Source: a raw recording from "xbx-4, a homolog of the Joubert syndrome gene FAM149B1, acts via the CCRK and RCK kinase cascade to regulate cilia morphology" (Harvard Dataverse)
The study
The authors study XBX-4, the worm homolog of the Joubert syndrome protein FAM149B1, in sensory cilia. They film GFP-tagged XBX-4 in live wild-type and dyf-18 mutant worms; DYF-18 is the CCRK kinase.

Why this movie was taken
It is one of many recordings of AWA, amphid and phasmid cilia, collected to make kymographs and measure particle velocities. All deposited recordings are included, also those filed as not moving or discarded, so movement should not be assumed. This one is a dyf-18 mutant head, imaged at the cilia of the AWA olfactory neuron. Grey is XBX-4::GFP (488 nm), from a gpa-4-derived AWA promoter (promoter and tag order inferred from the file name). Dendrites and autofluorescence may also appear. Single plane, 512 x 512 px, 0.133 µm per pixel; 29 frames, 0.301 s apart, 0 to 8.4 s. No stimulus is recorded; age, immobilisation and orientation are unknown. Lightly smoothed, fixed contrast with gamma 0.5, so bright spots may clip and brightness is not comparable between movies; no bleach correction. The stack was probably motion-aligned: shifting black edges and whole-image jumps or rotations can be artefacts.

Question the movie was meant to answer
Where is XBX-4::GFP in AWA in a dyf-18 mutant, and does any of the signal move along the cilia during the recording?

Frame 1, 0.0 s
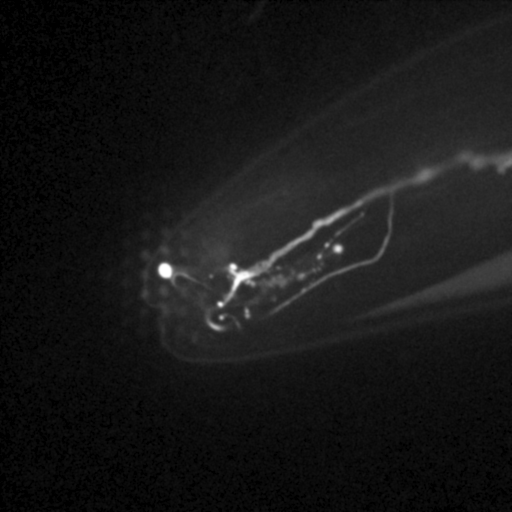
The AWA olfactory neuron sends a dendrite forward to the nose, where its cilium normally leaves the amphid channel and branches into an arbor wrapped by sheath glia, exposing odorant receptors. In C. elegans cilia, kinesin-2 carries IFT trains outward along axonemal microtubules and dynein returns them. DYF-18/CCRK acts with the MAK kinase DYF-5 to regulate these microtubules; earlier work reported that AWA cilia lacking DYF-18 become long and poorly branched. This recording asks where XBX-4::GFP, the FAM149B1 homolog, settles without that kinase, and whether any of it travels along the cilia.

XBX-4::GFP now fills a distal dendrite and concentrates in its forked ending, probably the ciliary base region. Beyond it, the reporter marks short curled processes and a very bright accumulation near the nose tip, perhaps a swollen ciliary ending. A thin process about 25 µm long runs back from near the nose and bends up to the dendrite. It could be an overgrown cilium turned backward, though a dendritic side branch or a process merely crossing in projection would look similar. Puncta between the two may be XBX-4 in partly focused cilia, vesicles or autofluorescence. No regular arbor is evident in this plane, consistent with the mutant. One frame cannot reveal transport.

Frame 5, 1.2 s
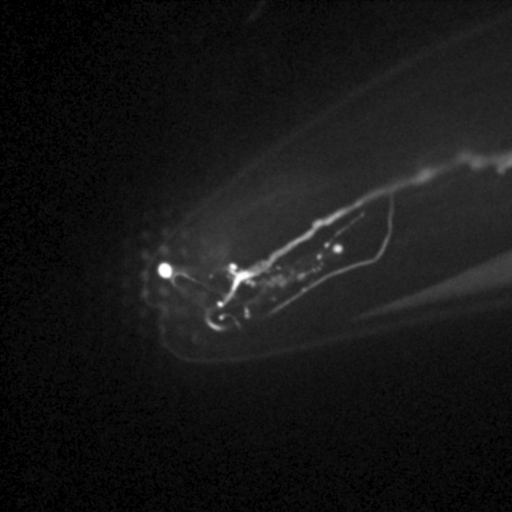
The AWA neuron keeps XBX-4::GFP in the same places over this 1.2 s, and no punctum can be followed moving steadily along a process. IFT in other C. elegans cilia runs at roughly 0.5 to 1.2 µm/s, so a distinct particle would have travelled about 0.6 to 1.4 µm, enough to notice. Instead, the nose accumulation, the forked dendritic ending and a small bead on the long thin process all stay put to within about 0.1 µm, suggesting that these are retained pools. XBX-4 could still travel as faint particles hidden by the even signal filling the processes, or exchange by diffusion without changing the pattern.

The weaker structures are equally steady: the paired puncta beside the curled ending remain two, and the fine arc keeps its strength and its link to the bright dot beside it. XBX-4 is therefore not visibly redistributing within these thin, curved structures. The evenly spaced faint dots around the nose accumulation are probably optical ghosts of it, not vesicles.

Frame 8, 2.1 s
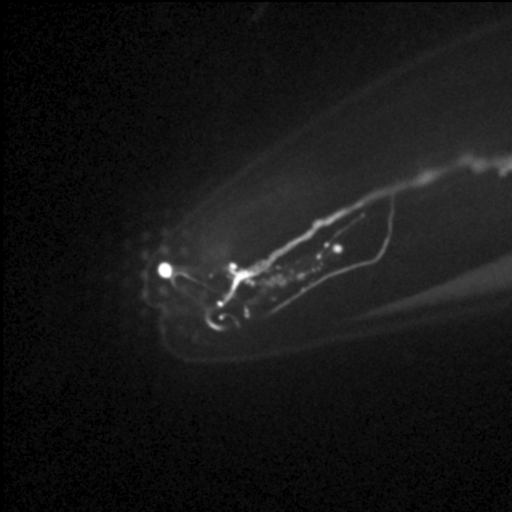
The AWA neuron still holds its XBX-4::GFP pools in place, with no transport visible by 2.1 s. A particle moving at ordinary IFT speeds would by now have covered about 1 to 2.5 µm, yet the bead on the long thin process has shifted by only a fraction of a micrometre, no more than the jitter of the surrounding structures. That favours XBX-4 being anchored or crowded there rather than riding a train. It does not show that IFT has stopped, since other cargo could move unlabelled.

Some of the puncta beside the dendrite lead into a fine process ending in a small fixed dot. This makes a partly focused, backward-running ciliary branch more likely for that part of the cluster, with XBX-4 perhaps retained at its tip, although vesicles next to a neurite could look the same. The proximal dendrite and background tissue shift slightly, probably from a small head movement or image alignment.

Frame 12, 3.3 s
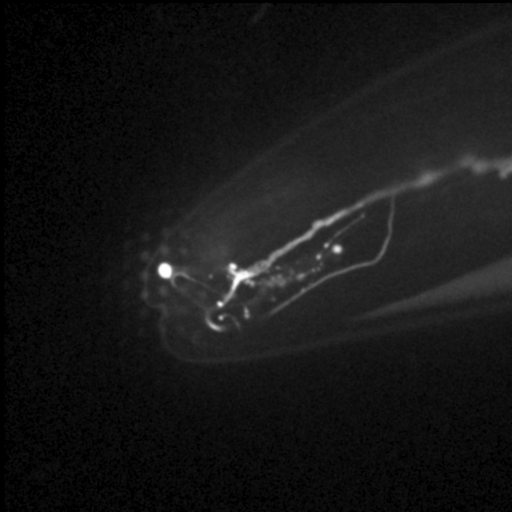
The AWA neuron holds its XBX-4::GFP distribution essentially unchanged through 3.3 s. The bead on the long thin process, the puncta beside the dendrite and the dot ending the fine branch keep their spacing to about 0.1 µm. An IFT particle would cover only about 0.15 to 0.36 µm between frames, so a bright one should have been traceable, and the lack of any such track strengthens the case for retained pools.

Apart from its bead, the long process carries a fairly even signal that dims over its last few micrometres before it meets the dendrite, about 23 µm behind the forked ending, with no swelling at that end. XBX-4 there may be mostly soluble and spread by diffusion, which would leave a steady pattern even while molecules move. The missing end accumulation and apparent contact with the dendrite make a dendritic side branch as plausible as an overgrown, backward-turned cilium; a single plane cannot show whether the two are joined.

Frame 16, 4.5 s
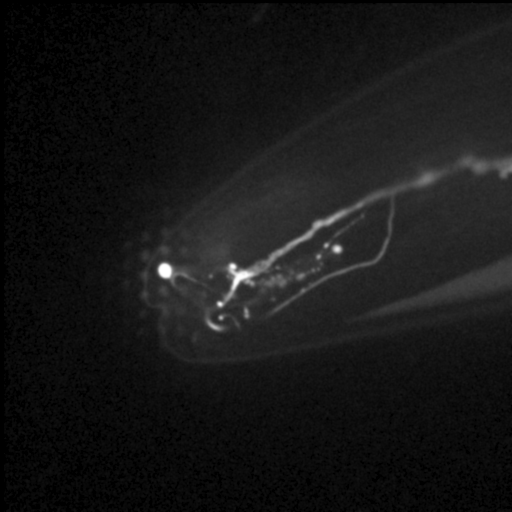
The AWA neuron shows no XBX-4::GFP particle moving along its processes through 4.5 s. The bead on the long process, the puncta beside the dendrite and the dot on the fine branch all remain in place, so the retained pools now outlast the time an IFT particle would need to travel about 2 to 5 µm.

Two thin, much dimmer strands run back from the nose accumulation, one toward the nose-ward arm of the forked ending and a fainter one toward the curled ending. This fits a swollen ciliary end connected through a slender shaft, where XBX-4 may be held by binding or by poor return transport; a membrane bulge with more volume would also look brighter. Because that spot is clipped, its constant appearance cannot exclude slow gain or loss. Neither strand carries a traceable particle or changes clearly in strength.

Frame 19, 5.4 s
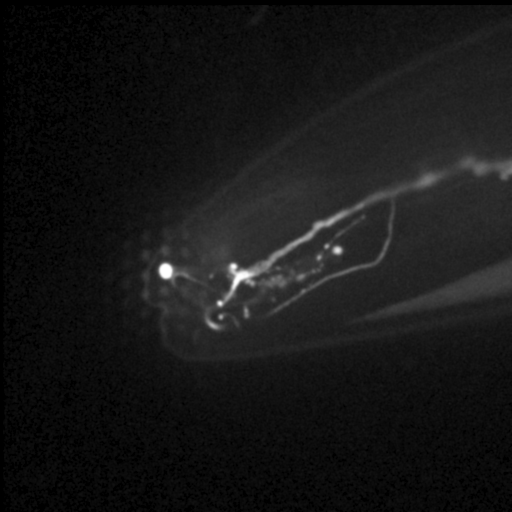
The AWA neuron still moves no distinct XBX-4::GFP particle by 5.4 s, while the head begins a small rotation of about half a degree. The round body and fine branch shift one way and the curled ending the other, each by 0.1 to 0.2 µm, so these structures keep their spacing.

The long process carries a faint, broad excess of XBX-4::GFP, roughly 10 to 20% above the local average. It lay about 6 µm from the dendrite junction near 2 s, 8 to 9 µm away at 4.2 to 4.8 s, and lies about 12 µm away now. This could be a dilute load drifting toward the nose at 1.5 to 2 µm/s, faster than usual IFT, but it is near the noise, and uneven focus could imitate it.

A round body about 1 µm across, beside the puncta, has no stalk in this plane. It could be a swollen ciliary ending whose shaft lies out of focus, or a vesicle shed by the cilium and held by glia, since sheath glia take up vesicles from AWA (PMC8492061); an autofluorescent granule is also possible. The swellings along the proximal dendrite stay fixed, suggesting stable varicosities.

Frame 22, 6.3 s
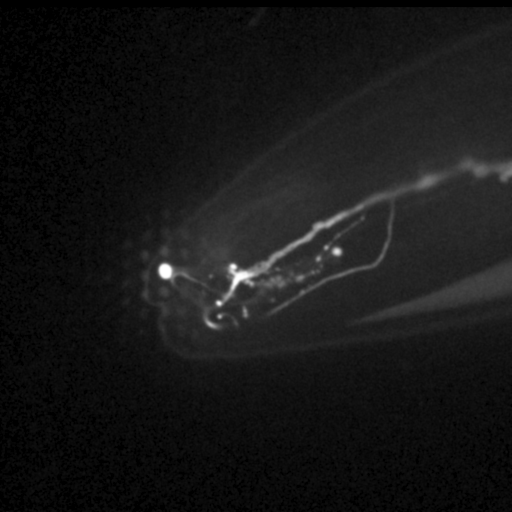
The AWA neuron still shows no distinct XBX-4::GFP particle moving by 6.3 s, and its beads, puncta and round body keep their spacing while the head finishes a rotation of nearly one degree begun just after 5.1 s. One connection is easier to see with that rotation: the dim strand from the nose accumulation gains roughly half in contrast and can be followed about 7 to 8 µm, to the nose-ward arm of the forked dendritic ending. This strengthens the idea that the accumulation is the swollen end of a slender cilium arising there, although the strand could pass over or under the fork without joining it.

The strand sharpens along much of its length within 0.9 s, with no bright particle or advancing front. IFT would carry XBX-4 only about 0.5 to 1.1 µm in that time, so the tilt of the head explains this better than new delivery. The faint excess on the long process stays about 12 µm from the dendrite junction, so any load there is not advancing steadily. The contrast between dim shaft and bright end suggests that XBX-4 is retained distally, or simply fills a larger volume there.

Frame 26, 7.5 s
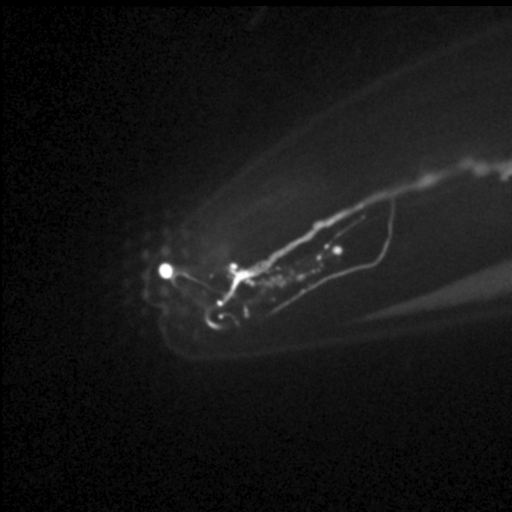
The AWA neuron still carries no distinct XBX-4::GFP particle along its processes through 7.5 s. IFT would have moved one about 0.6 to 1.4 µm in this interval, yet the bead on the long process, the puncta and the dot on the fine branch keep their spacing as the head rotates partway back. Pools that persist this long are hard to explain as brief pauses of moving trains. The faint excess on the long process now lies about 15 µm from the dendrite junction, again nearer the nose. Its stop and restart could reflect irregular transport, but it remains too weak and diffuse to call a particle.

In the curled ending, the central dot joins the fine arc beside it, as it has since the recording began. This suggests one hooked process with XBX-4 concentrated at one end, rather than a separate vesicle. Such a hook could be an overgrown cilium bent within a confined space, which would fit loss of DYF-18's control over microtubules, but the reporter does not show the axoneme.

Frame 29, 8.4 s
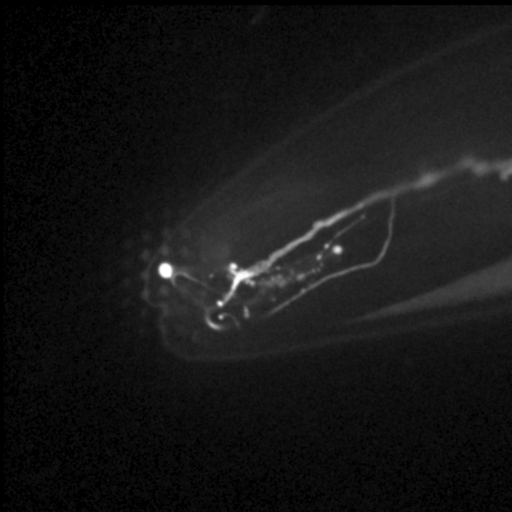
The AWA neuron ends the recording with its XBX-4::GFP pools where they began and no distinct particle that can be followed along a process. In 8.4 s, IFT would carry a particle about 4 to 10 µm, so a fast one could have crossed the whole strand between the nose accumulation and the forked ending. The strand stays visible without a moving spot.

The nose-ward end of the long process, dimmer around 6 to 7.5 s, is again as clear as in the first seconds while the head rotates partly back, so focus explains this better than growth or delivery. The faint excess on this process lies about 15 to 18 µm from the dendrite junction, completing an uneven drift of roughly 1.8 µm/s since 1.8 s. Slow flow, motor-driven dilute cargo or uneven focus could all produce it.

In this mutant AWA, XBX-4 therefore probably sits mainly in the dendritic ending and in static ciliary swellings and puncta, held by binding or confinement. Faint, rare or diffusive movement remains possible. This movie alone cannot attribute the stillness to loss of DYF-18.

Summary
AWA normally extends a cilium from its dendritic tip into a branched odorant-sensing arbor, which IFT builds and maintains. DYF-18, acting with DYF-5, regulates the axonemal microtubules. In this mutant head at 0.0 s, XBX-4::GFP fills the dendrite, concentrates in its forked ending, and marks a curled, hooked process, a bright nose accumulation, puncta and a thin process about 25 µm long. No regular arbor is visible in this plane.

The pattern persists to 8.4 s. Beads, puncta and the round body keep their spacing to about 0.1 to 0.2 µm while the head rotates by nearly one degree between 5.1 and 6.3 s and then partly back. The strand behind the nose accumulation became clearer with that rotation, without a travelling spot, so tilt or focus probably explains it. XBX-4 is therefore probably held in stable pools by binding or confinement, with a soluble fraction possibly spreading along the processes. The one hint of movement is a faint, broad excess on the long process that drifted unevenly toward the nose.

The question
Partly answered. XBX-4::GFP lies in the dendrite, strongest in its forked, probably ciliary-base ending, and in presumed ciliary structures: the curled ending and the nose accumulation with its dim strands. The frames at 0.0, 2.1, 4.5, 6.3 and 8.4 s show these pools unchanged. No distinct particle moved, although ordinary IFT could have carried one 4 to 10 µm; on the long process, a moving spot about a third as bright as the process would have been detected. The faint excess there, roughly 10 to 20% above average, went from about 6 µm from the dendrite junction at 1.8 s to 15 to 18 µm at the end, or about 1.8 µm/s. It is close to the noise and could reflect uneven focus; a second dyf-18 recording, apparently of the same head, did not clearly repeat it but kept the same overall pattern for 63 s. Faint, rare or slow particles and diffusion remain possible, and the clipped nose signal could hide gain or loss. No marker identifies base, axoneme or cilium. Two wild-type recordings from the dataset show fine branches near the nose and neither the bright nose accumulation nor the long process in the frames viewed, but their transport was not measured. The stillness therefore cannot be attributed to loss of DYF-18.

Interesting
1. The nose accumulation, about 2 µm wide in this clipped view, sits on a dim, slender strand. It could be a swollen ciliary end retaining XBX-4, or simply a larger volume. Loss of the related kinase ICK makes IFT proteins overaccumulate at bulged ciliary tips in other cells (PMC8500422). Confidence is moderate for a swelling, low for retention. Compare it with soluble and membrane markers, add a tubulin marker, and use FRAP at low exposure.

2. The long process appears to meet the dendrite about 23 µm behind the fork. It could be an ectopic dendritic branch, a backward-growing cilium or a crossing neurite. AWA grows ectopic branches from the ciliary base when IFT is lost (PMC11593760), an alternative identity for the processes nearer the fork. Confidence in its identity is low. Z-stacks with a transition-zone marker and an axonemal marker would distinguish these, and DYF-18 rescue in AWA would test cause. Faster, brighter imaging would test the faint drift.

3. The round body beside the puncta, about 1 µm across, has no visible stalk. It might be a ciliary vesicle captured by glia, which do take up vesicles from AWA (PMC8492061), an out-of-focus branch end or an autofluorescent granule. Confidence is low. Image labelled glial membrane with an AWA membrane marker, and check unlabelled worms.

